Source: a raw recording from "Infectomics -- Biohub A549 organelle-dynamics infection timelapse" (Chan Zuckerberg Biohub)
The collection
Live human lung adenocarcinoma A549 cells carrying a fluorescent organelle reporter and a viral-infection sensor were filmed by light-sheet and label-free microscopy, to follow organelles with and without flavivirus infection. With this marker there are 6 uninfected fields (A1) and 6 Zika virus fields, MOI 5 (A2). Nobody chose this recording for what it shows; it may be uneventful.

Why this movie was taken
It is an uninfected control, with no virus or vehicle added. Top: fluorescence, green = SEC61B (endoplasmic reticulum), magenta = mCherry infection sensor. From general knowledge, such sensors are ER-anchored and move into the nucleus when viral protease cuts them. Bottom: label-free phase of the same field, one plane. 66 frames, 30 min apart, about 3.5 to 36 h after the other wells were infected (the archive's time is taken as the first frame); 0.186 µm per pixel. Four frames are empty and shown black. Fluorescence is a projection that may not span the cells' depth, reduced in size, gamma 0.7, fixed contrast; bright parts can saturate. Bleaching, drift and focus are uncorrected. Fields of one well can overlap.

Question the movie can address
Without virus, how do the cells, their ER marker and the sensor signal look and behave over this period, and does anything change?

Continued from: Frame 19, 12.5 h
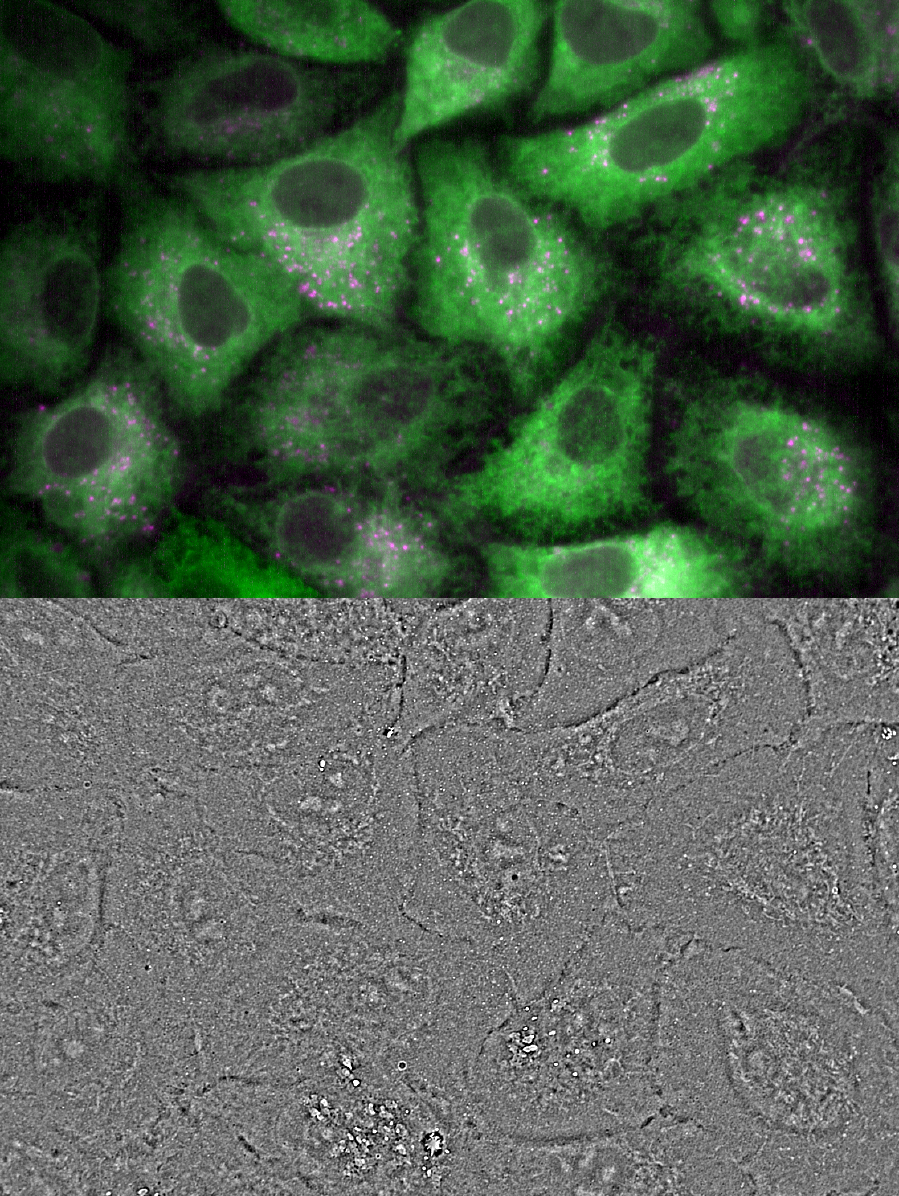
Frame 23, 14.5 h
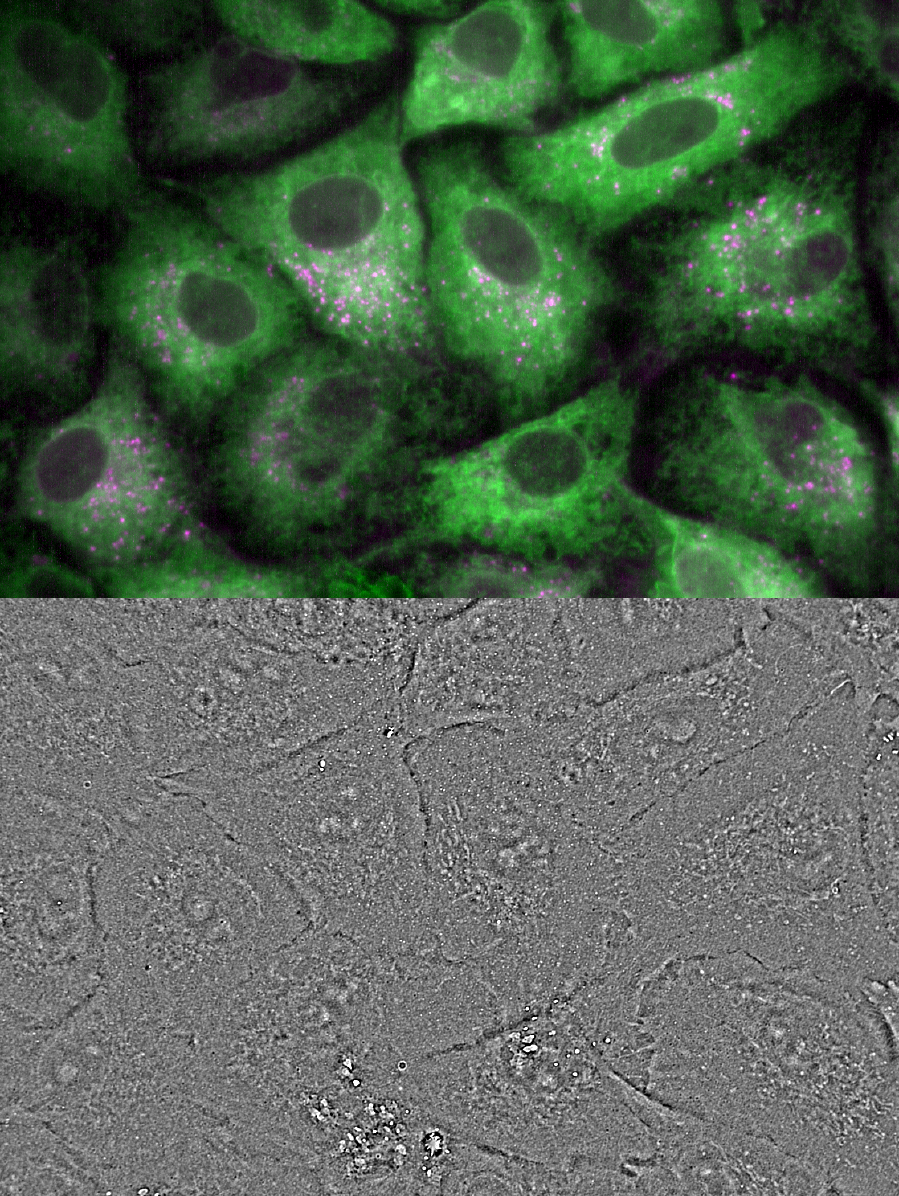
The lacy-ER cell is reorienting. Its upper-left side straightens into a taut, thick phase border from 13.0 h, its cytoplasm extends toward the left, and its nucleus swings from upright to nearly horizontal by 14.0 h. SEC61B keeps its meshwork and nuclear rim throughout, so ER and nucleus probably turn together as actomyosin tension and adhesions are redistributed.

The bright bottom cell crawls rightward and by 14.0 h sends a tapered, SEC61B-containing process up beside the lacy-ER cell, narrowing the gap between them. The puncta-rich dim cell to its left moves down and right until its nucleus leaves the field, which is migration, not loss.

The central nucleus stays a smooth oval, strengthening the reading that its small lobe was drawn back. The lower-right nucleus is indented again at 13.0 and 14.0 h, while the right-hand nucleus lies to one side of its ER and puncta by 14.5 h. Sensor puncta remain cytoplasmic, without nuclear filling.

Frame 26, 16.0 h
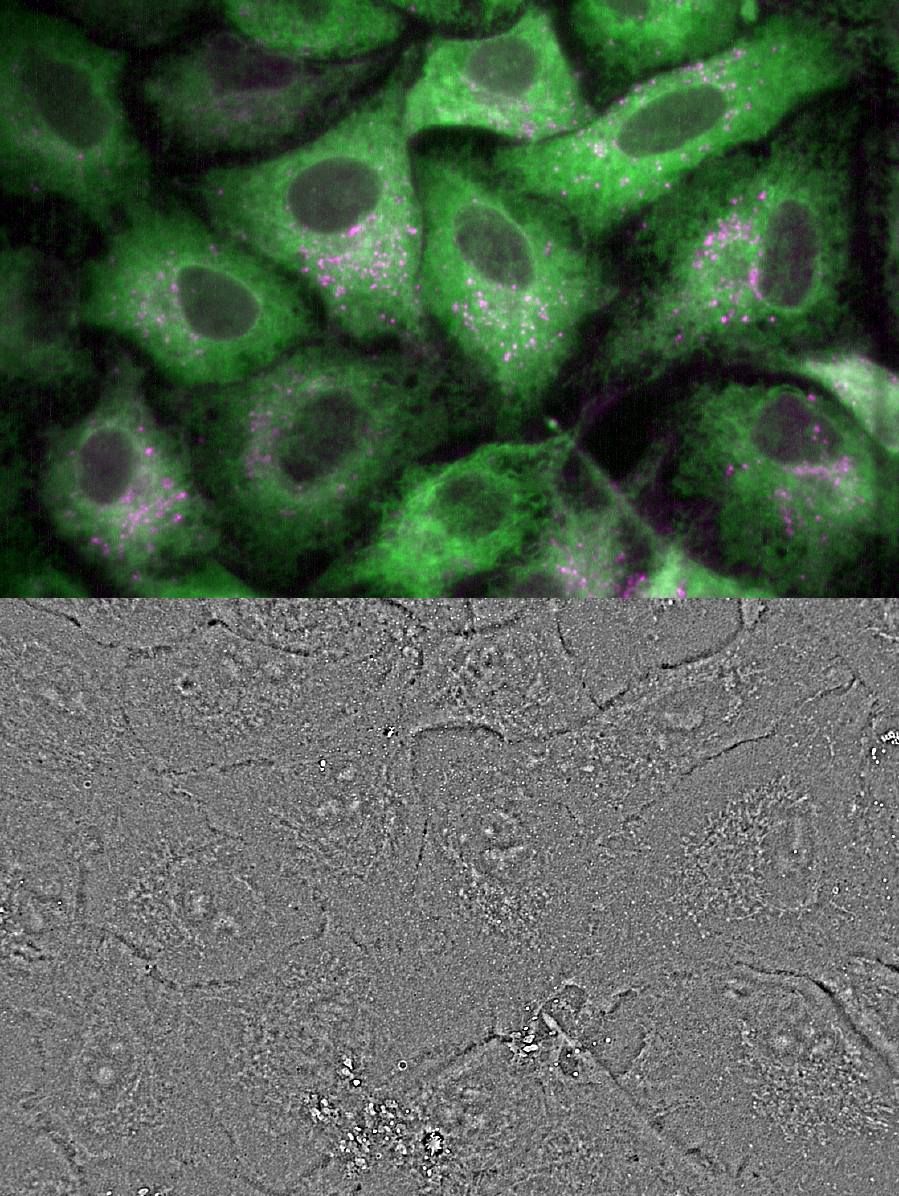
The lacy-ER cell and its bright bottom neighbour are pulling apart while staying tethered. The lacy-ER cell slides down and left, so its nucleus and most of its ER withdraw from its upper-right tip, which is left drawn out. The bright cell's body sinks toward the lower edge, and its broad process thins by 16.0 h into a straight strand, also seen in phase, probably under tension at a remaining adhesion. A dim, puncta-bearing cell pushes between them, perhaps the one that left earlier.

The lower-right cell's left margin also withdraws, opening a dark gap crossed by faint strands that resemble retraction fibres. SEC61B remains a meshwork in both contracting cells.

In the right-hand cell, the nucleus becomes a broader, upright oval with a clear SEC61B rim, while puncta collect on its left around dense ER. This suggests the earlier narrowing was mostly overlying ER. The lower-right puncta form a band beside the nucleus. No nucleus fills with sensor.

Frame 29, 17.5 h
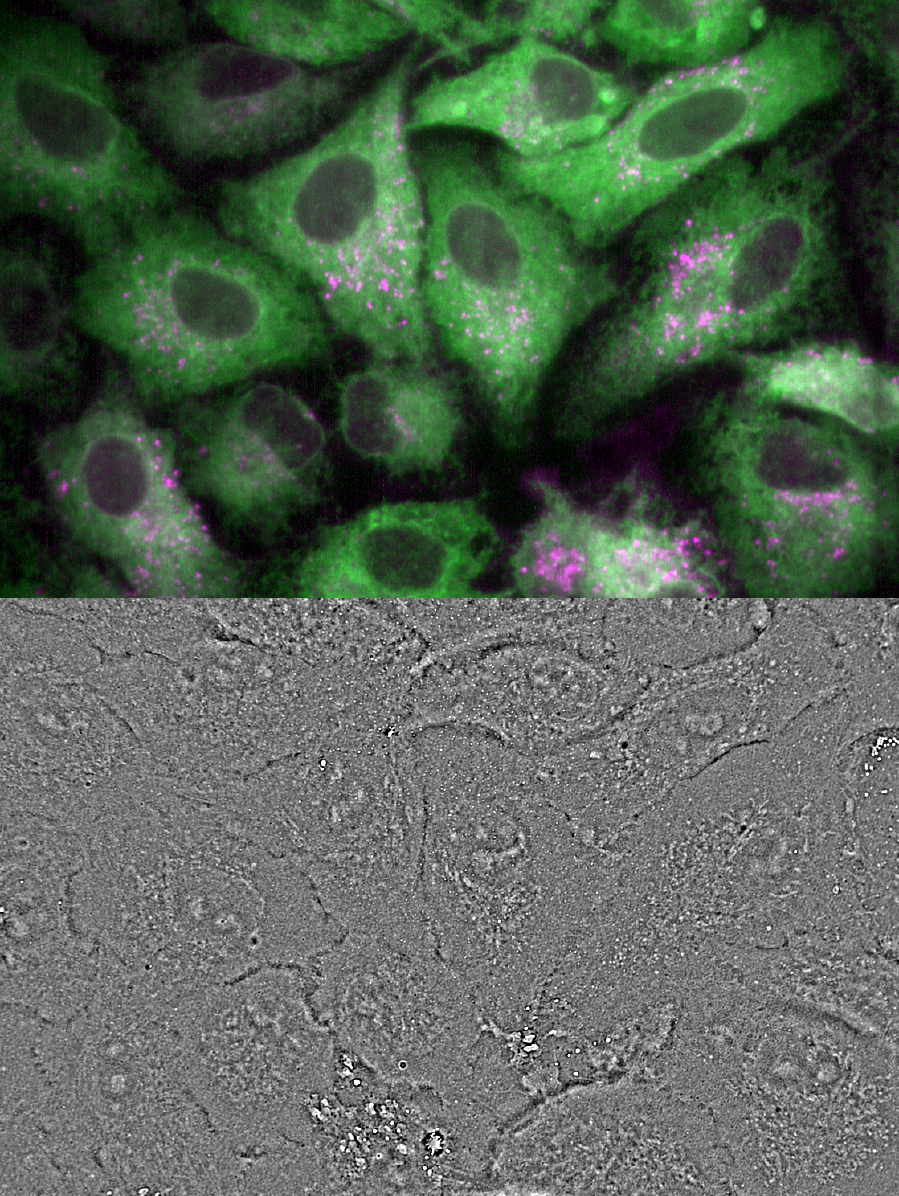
The dim cell left of the lacy-ER cell completes mitosis within about an hour, the second division here. It is flat at 16.0 h. By 16.5 h it is an oval body with a thick phase rim and fine retraction fibres, and its SEC61B-rimmed nucleus is replaced by a small ER-free centre, probably spindle and chromosomes. Two separated cells replace it at 17.0 h, and by 17.5 h both have SEC61B-outlined nuclei, so ER membrane has rebuilt the envelopes quickly. Each daughter inherits sensor puncta. ER and puncta lie mostly on the side away from the sibling, with nuclei facing it, as expected if each centrosome stays poleward.

The bright bottom cell's strand is gone by 16.5 h, so its last adhesion probably released. Beside it, the puncta-rich cell withdraws behind a thick phase margin, then extends ruffles by 17.5 h. Faint sensor haze extends beyond its ER, perhaps soluble mCherry in thin lamellae.

No nucleus fills with sensor, even after envelope breakdown.

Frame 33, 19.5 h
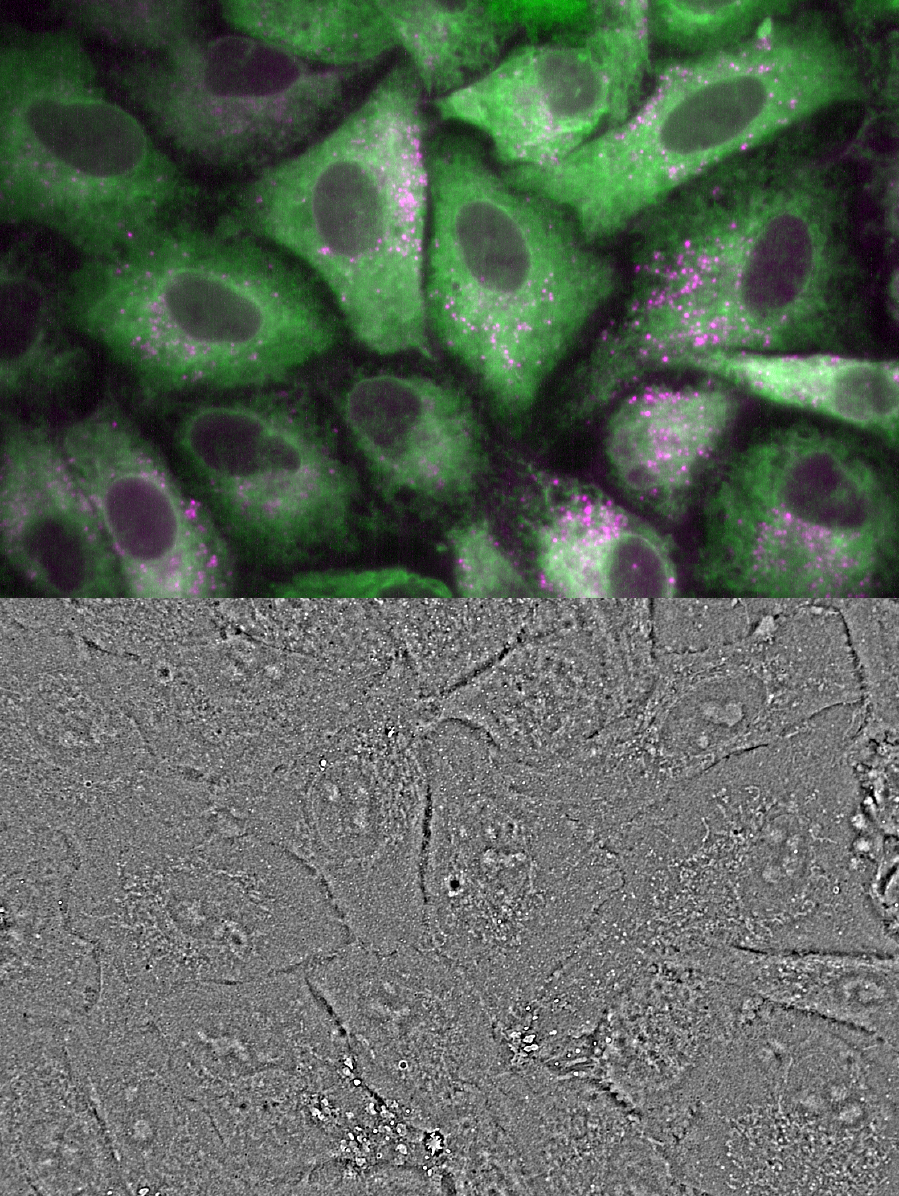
The crowded area at the bottom edge sorts into separate cells. The puncta-rich cytoplasm there, next to the bright bottom cell, pushes a lobe upward at 18.0 h. From 18.5 h that lobe is a distinct compact cell or fragment, while the part below shows a clear SEC61B-free nucleus. Two overlapping neighbours crawling apart is the likeliest explanation. The upper body shows no clear nucleus, so ER may be veiling one, or it may be an anucleate fragment; without visible mitotic stages, I would not call this division.

At the right margin another cell probably divides: phase shows a rounded body with fibres reaching its old border at 19.0 h and blebbing bodies in its place at 19.5 h, much like the first division. Most of it lies outside the field, so death is not yet excluded.

The recent daughters spread and stay interphase-like. The right one has a smooth oval nucleus, whereas the left one's now has a large and a small lobe, perhaps from uneven envelope reassembly or later squeezing.

In the upper-central cell, sensor puncta shift from below the nucleus to the taut border beside its neighbour, probably by vesicle transport as its tail shortens. The bright cell at the right margin stretches into a tapered process. Nuclear sensor tint remains faint; its small step up at 18.5 h is shared by the empty background, so nothing indicates activation.

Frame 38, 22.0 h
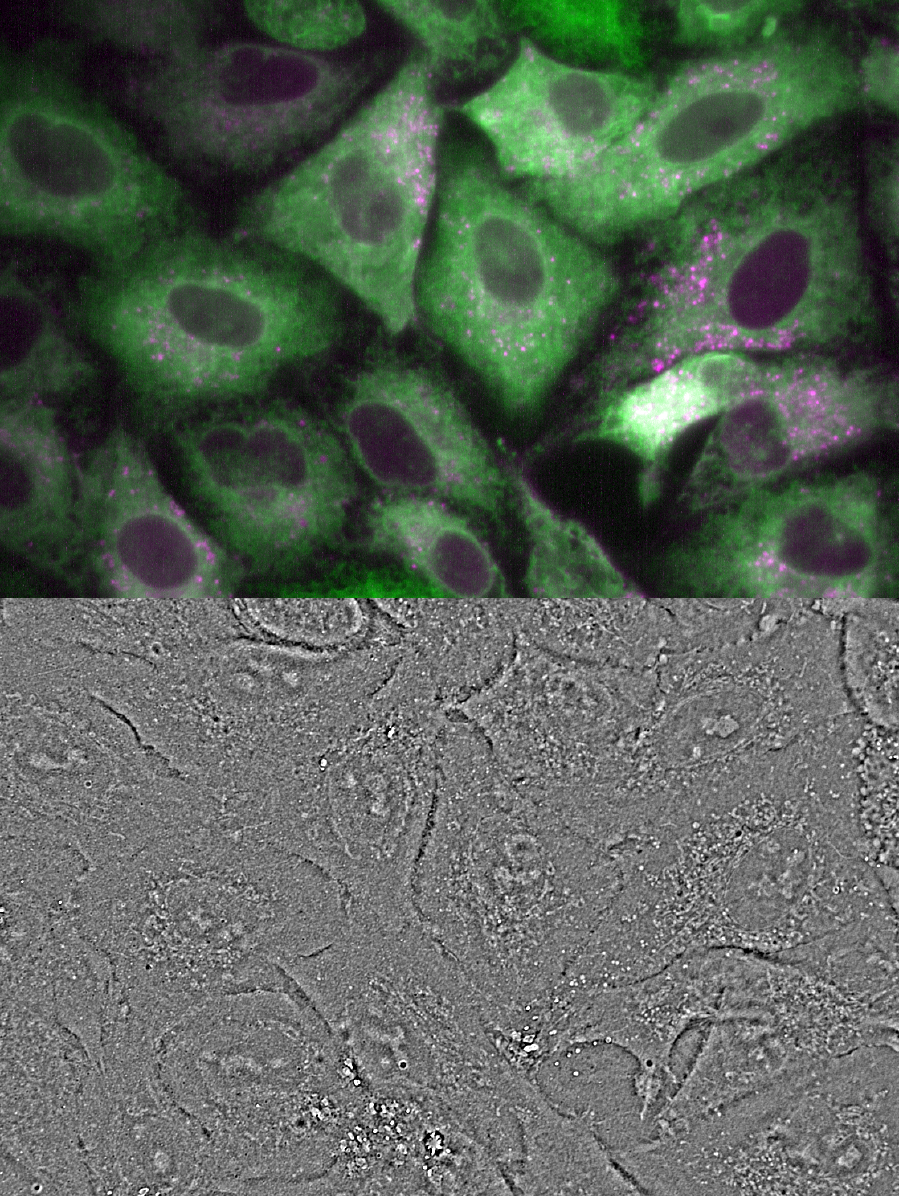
Two cells near the right margin pass each other. The bright spindle-shaped cell pushes its tapered process along the lower border of the large right-hand cell. Its thicker, SEC61B-rich body follows from 21.0 h, bringing a dim, ER-rimmed nucleus into view by 22.0 h and extending a small process into the gap. The compact body moves the opposite way. Its nucleus becomes visible from 20.0 h and is clear by 21.0 h, so it was a whole cell with ER veiling its nucleus, not an anucleate fragment. Fine phase strands, probably retraction fibres, mark the gap opening behind it. The puncta-rich bottom cell crawls out of the field, trailing a tail of lacy ER.

The left daughter's nucleus remains lobed, with SEC61B-lined folds, which favours a lasting shape defect over brief squeezing. The upper-central nucleus also becomes indented. At 22.0 h a compact oval cell with a thick phase rim appears at the top edge, perhaps rounding for mitosis. Sensor puncta stay cytoplasmic, without activation.

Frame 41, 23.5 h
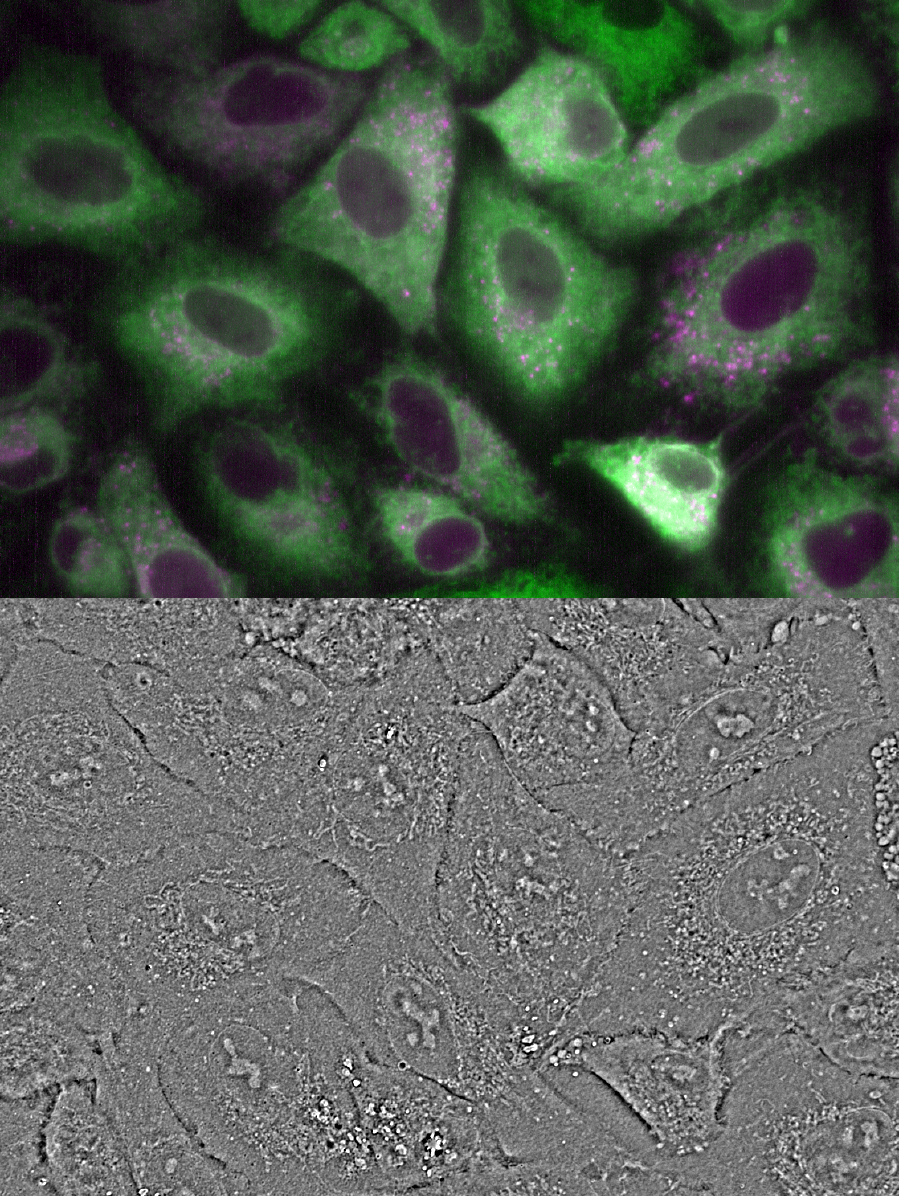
Two cells go through division here. At the lower left edge, a flat cell at 22.0 h is a rounded body with a thick phase rim and an ER-poor centre by 22.5 h. Two bodies replace it at 23.0 h, and by 23.5 h both hold SEC61B-outlined nuclei, repeating the rapid envelope rebuilding seen before. Sensor sits beside each new nucleus, on the side away from the sibling, rather than filling it, as in the earlier pair. The oval cell at the top edge has already become two bodies at 22.5 h, and the nearer one shows a small ER-poor centre by 23.0 h, probably its re-forming nucleus.

The bright spindle cell broadens the process it had put into the gap, draws its body in behind it and becomes a triangle with taut, concave edges. Its former neighbour withdraws to the right margin, leaving faint strands, probably retraction fibres.

The upper-central nucleus smooths to an oval. The lobed daughter nucleus keeps a notch and a smaller lobe under partly overlying ER. Several nuclei look more tinted because SEC61B over them has thinned; in the large right-hand cell the nuclear sensor signal itself stays roughly level, so no activation appears.

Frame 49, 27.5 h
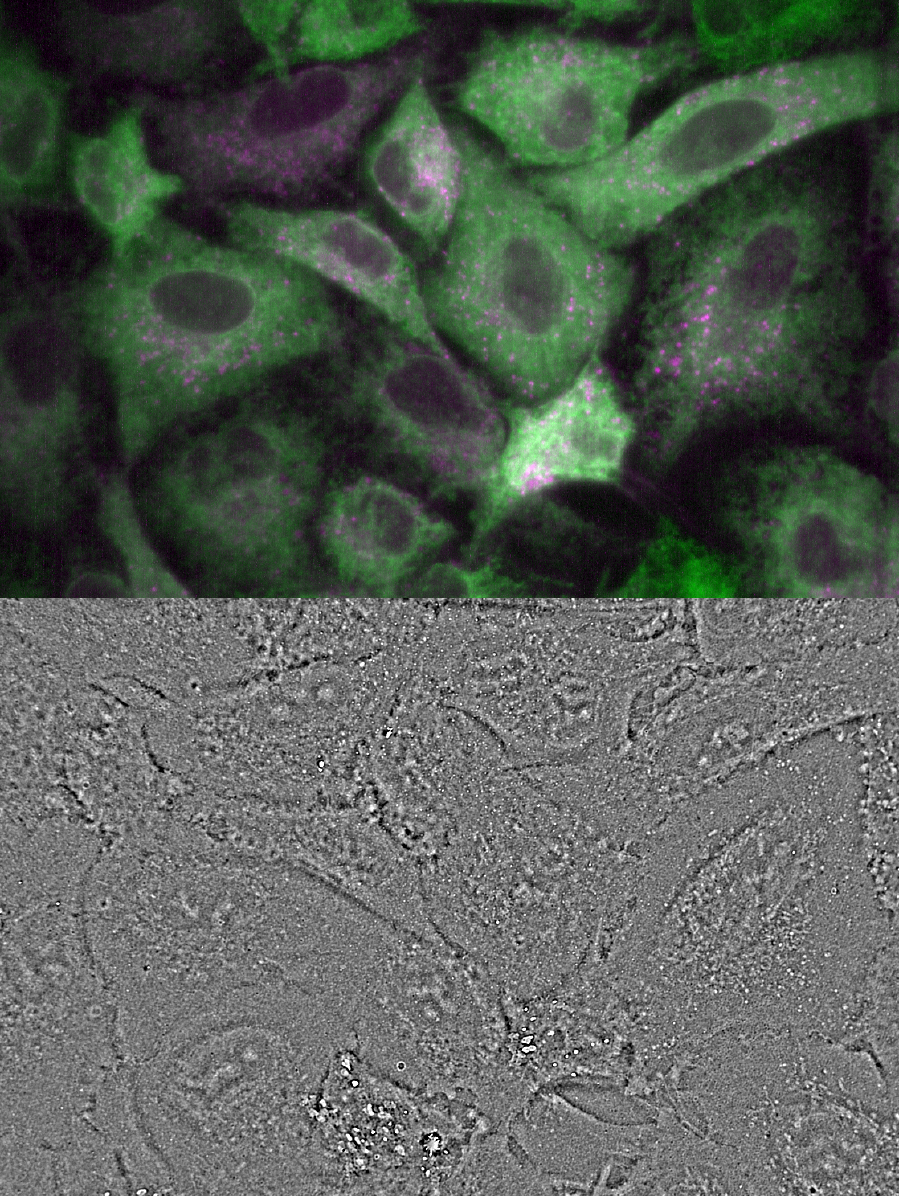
Two more cells divide, so proliferation continues without virus. The upper-central cell narrows at 25.0 h, and its phase margin thickens and draws inward by 25.5 h. By 26.0 h it is compact, its SEC61B-rimmed nucleus replaced by an irregular ER-poor centre, probably chromosomes and spindle, with sensor puncta around it. Two daughters follow by 26.5 h and have ER-outlined nuclei by 27.0 h; by 27.5 h the lower one stretches a tail between its neighbours. The upper daughter keeps most of its puncta on the side away from its sibling, as in the earlier divisions. The upper-left cell, flat at 26.0 h, contracts behind a thick phase rim at 26.5 h and is replaced at 27.0 h by a rounded body and a second body at the edge, probably its daughters; the nearer one then respreads with spiky margins.

The bright triangular cell elongates, then reverses, pulling in its rear and wedging beneath the central cell.

Nuclear sensor tint looks weaker after the defocused 25.5 h frame because more SEC61B now overlies several nuclei, while their sensor signal stays level; a new focal plane explains this better than sensor loss. No nucleus fills with sensor.

